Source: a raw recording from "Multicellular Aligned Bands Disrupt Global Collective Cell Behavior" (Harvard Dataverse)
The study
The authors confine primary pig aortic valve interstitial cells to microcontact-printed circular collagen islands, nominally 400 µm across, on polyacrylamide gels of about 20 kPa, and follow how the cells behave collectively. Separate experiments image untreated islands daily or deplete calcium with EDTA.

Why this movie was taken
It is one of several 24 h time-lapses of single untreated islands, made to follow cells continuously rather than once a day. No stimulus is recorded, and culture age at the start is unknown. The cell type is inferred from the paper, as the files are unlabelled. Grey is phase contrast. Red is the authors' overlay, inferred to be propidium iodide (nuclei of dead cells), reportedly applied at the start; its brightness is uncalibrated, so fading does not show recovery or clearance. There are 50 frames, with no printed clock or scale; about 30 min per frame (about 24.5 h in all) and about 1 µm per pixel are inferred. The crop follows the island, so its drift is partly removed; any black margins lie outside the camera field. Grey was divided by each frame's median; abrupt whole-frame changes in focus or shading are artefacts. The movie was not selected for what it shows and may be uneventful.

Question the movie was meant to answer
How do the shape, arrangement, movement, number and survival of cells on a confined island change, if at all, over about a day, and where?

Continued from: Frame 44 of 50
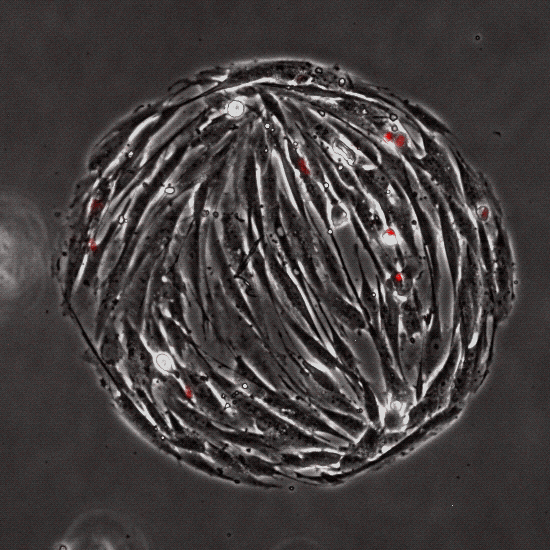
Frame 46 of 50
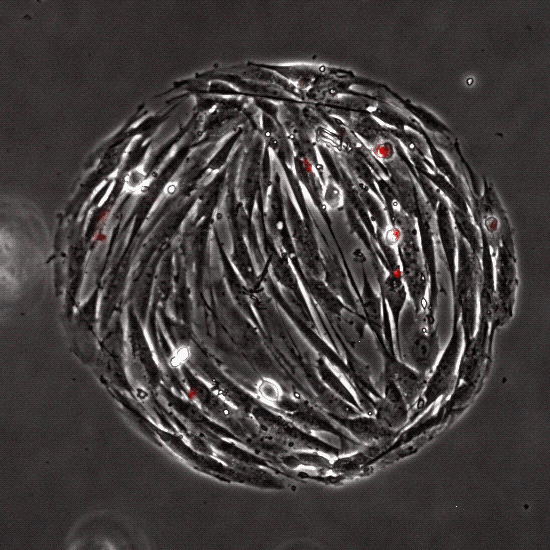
Cells keep passing through division while the upper focus blurs. The lower left interior cell stays round for about 1.5 h, then becomes a joined pair lying nearly across the neighbouring spindles. That could be a misaligned division, whose daughters may realign as they spread. However, the pair is smaller than the other pairs seen here and followed unusually long rounding, so a shrinking, dying cell also fits. The round cell at the upper focus gives way to spread cells, and the pair at the lower convergence point flattens within half an hour. New rings then appear in the lower interior and inside the upper left rim.

At the upper pole, a long, taut process now crosses the spindle tips, perhaps a rim cell spanning the defect. The lower left rim loses its dark bordering strand, leaving a fainter, thinner margin; that cell probably retracted or moved. The central gap stays open.

The propidium iodide spot shifts around its persistent bright body, favouring a turning loose corpse over an adjoining daughter. The upper right corpses now overlap. No clear new death appears.

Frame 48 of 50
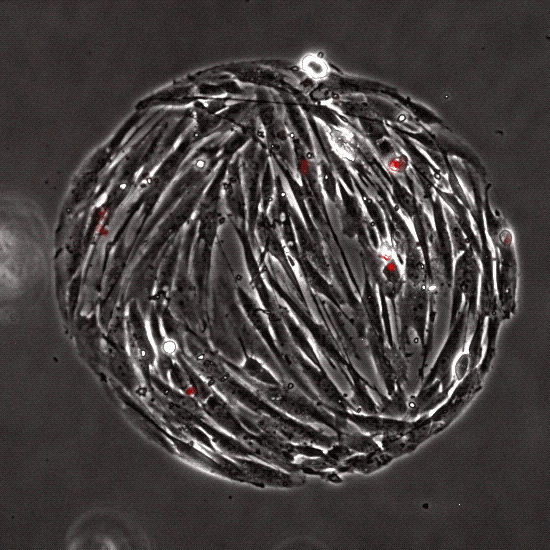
Some rounded cells rejoin the sheet, but cell withdrawal is opening space in the lower left interior. The lower interior ring lengthens along its neighbours within half an hour, then gives way to a dark, angular cell with a thin process, fitting division and re-spreading, although a second daughter is unresolved. The small joined pair turns more upright, then only one compact sphere remains nearby. One daughter may have flattened first, or the cell may be shrinking and coming loose. The upper left ring disperses among narrow cells.

Beside the opening, thin strands disappear and a smooth concave edge forms, as expected if actomyosin tension pulls spindles together after weak attachments are lost. The dark remnant also loses its long tail.

A large refractile ring appears on the top rim and persists, either a rounded rim cell or an arrival. The bright, ruffled body in the upper right interior is the loose one that settled there early, shifting among the spindles, not a cell retracting or blebbing. The labelled loose body slides against the old dead nucleus; no clear new death appears.

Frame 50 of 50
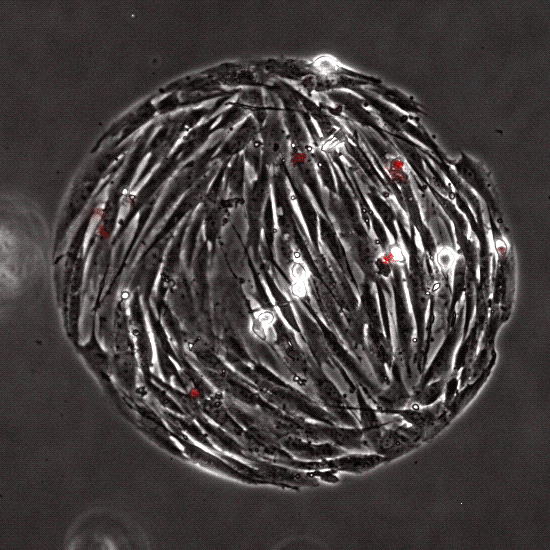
The island is still proliferating as the movie ends. In the central interior, a cell rounds into a large ring within half an hour, then becomes a touching pair roughly along its neighbours, about 30° off, strongly supporting division. The oval on the lower right rim becomes two elongated bodies, then flattens, probably as daughters re-spread. Two more cells round up, one right of the dark remnant and a lobed one beside the lower left opening; their fates are unseen.

The top-rim ring lengthens, then flattens onto a tapered base, favouring an adhering cell over loose debris. The loose body in the upper interior only shifts among the spindles, and the taut process across the upper pole shortens. A concave notch forms in the lower right rim, probably through local retraction.

A faint propidium iodide spot inside the left rim resembles a small, weakly labelled body seen nearby hours earlier, so it is not clear evidence of new death. Overall, unsynchronised divisions and transient gaps remodel a cohesive, two-pole sheet, with no clear wave of death; net cell number is unmeasured.

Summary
Valve interstitial cells on this island form one cohesive sheet. They probably hold it by balancing adhesion and cell-cell contact against actomyosin contraction, though no force was measured. From 0 h, rim cells follow the boundary while interior spindles cross the disc between two convergence points, a tight one at the lower right margin and a looser one inside the upper left. The upper one moves out toward the top margin by about 8.5 h and is sharpest near 19.5 h, later blurring. The rim smooths over the first half of the movie. Brief roundings begin by 1.5–2 h, pairs are clear from about 4 h, and cells keep rounding, pairing and re-spreading to the end, out of step with one another. Division withdraws spread area only briefly, because daughters usually flatten within 30–60 min.

Gaps open and close beside the array. The central gap widens from about 8 h, is partly covered by a spreading cell near 17.5 h and reopens by 18.5 h. Another space opens at lower left near 23.5 h. At 24.5 h the sheet remains intact and divisions continue.

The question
This movie answers it partly. Overall shape is clear: the island stays round and its outlined area rises only about 4%, while its outline becomes smoother, with radius variation falling from about 5.5% to 3.6% and local notches remaining (frames 1, 8, 50). Arrangement is clear too: two opposite poles are present at the start and end, and the upper one shifts from roughly half to three quarters of the radius (1, 18, 40). Cells crawl, retract and re-spread throughout the interior and rim (17–19, 33–38). Roughly sixty roundings, counted by eye, occur in both regions (4–21, 38–42, 50). Many resolve into pairs, so cell number probably rises, but I did not count cells, and 30 min sampling misses some outcomes. Death is rare: the original marked nuclei persist, and several later spots arrived on loose bodies (32–38). One small pair near 22.5 h could be a dying cell. Dye given only at the start could miss late deaths.

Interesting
First, the island keeps two opposite poles all day. Spindle cells in discs elsewhere form just two such +1/2 defects (PMC8767198), and such sites can carry compressive stress (PMC8478414). Two other untreated islands also converge at opposite ends, less cleanly. I am sure of the pattern, but not of the stress. Traction microscopy on several islands, with and without myosin inhibition, would test it.

Second, cells divide repeatedly in a crowded sheet, mostly along their neighbours: 13 of 18 pairs I could resolve lay within about 20° of the earlier local alignment. Exceptions lay near the upper pole, at the lower left rim near 10 h and in the lower left interior near 22.5 h. Crowding may not stop proliferation, and alignment, perhaps through retraction fibres, may guide spindles. The pairs were not a random sample. Faster imaging with a nuclear label, comparing division axes with local alignment, would test this.

Third, dead nuclei stay in the sheet for about a day, but not always in place. One beside the array is carried about 120 µm toward the upper pole, probably by moving neighbours, although its dye is invisible from 10 to 12 h. Another stays on a shrinking dark remnant beside the persistent central gap. Corpse removal may be slow, and remnants may hinder closure. Persistence is fairly sure, causation speculative. Ablating single cells while labelling membranes and phagosomes would test it.

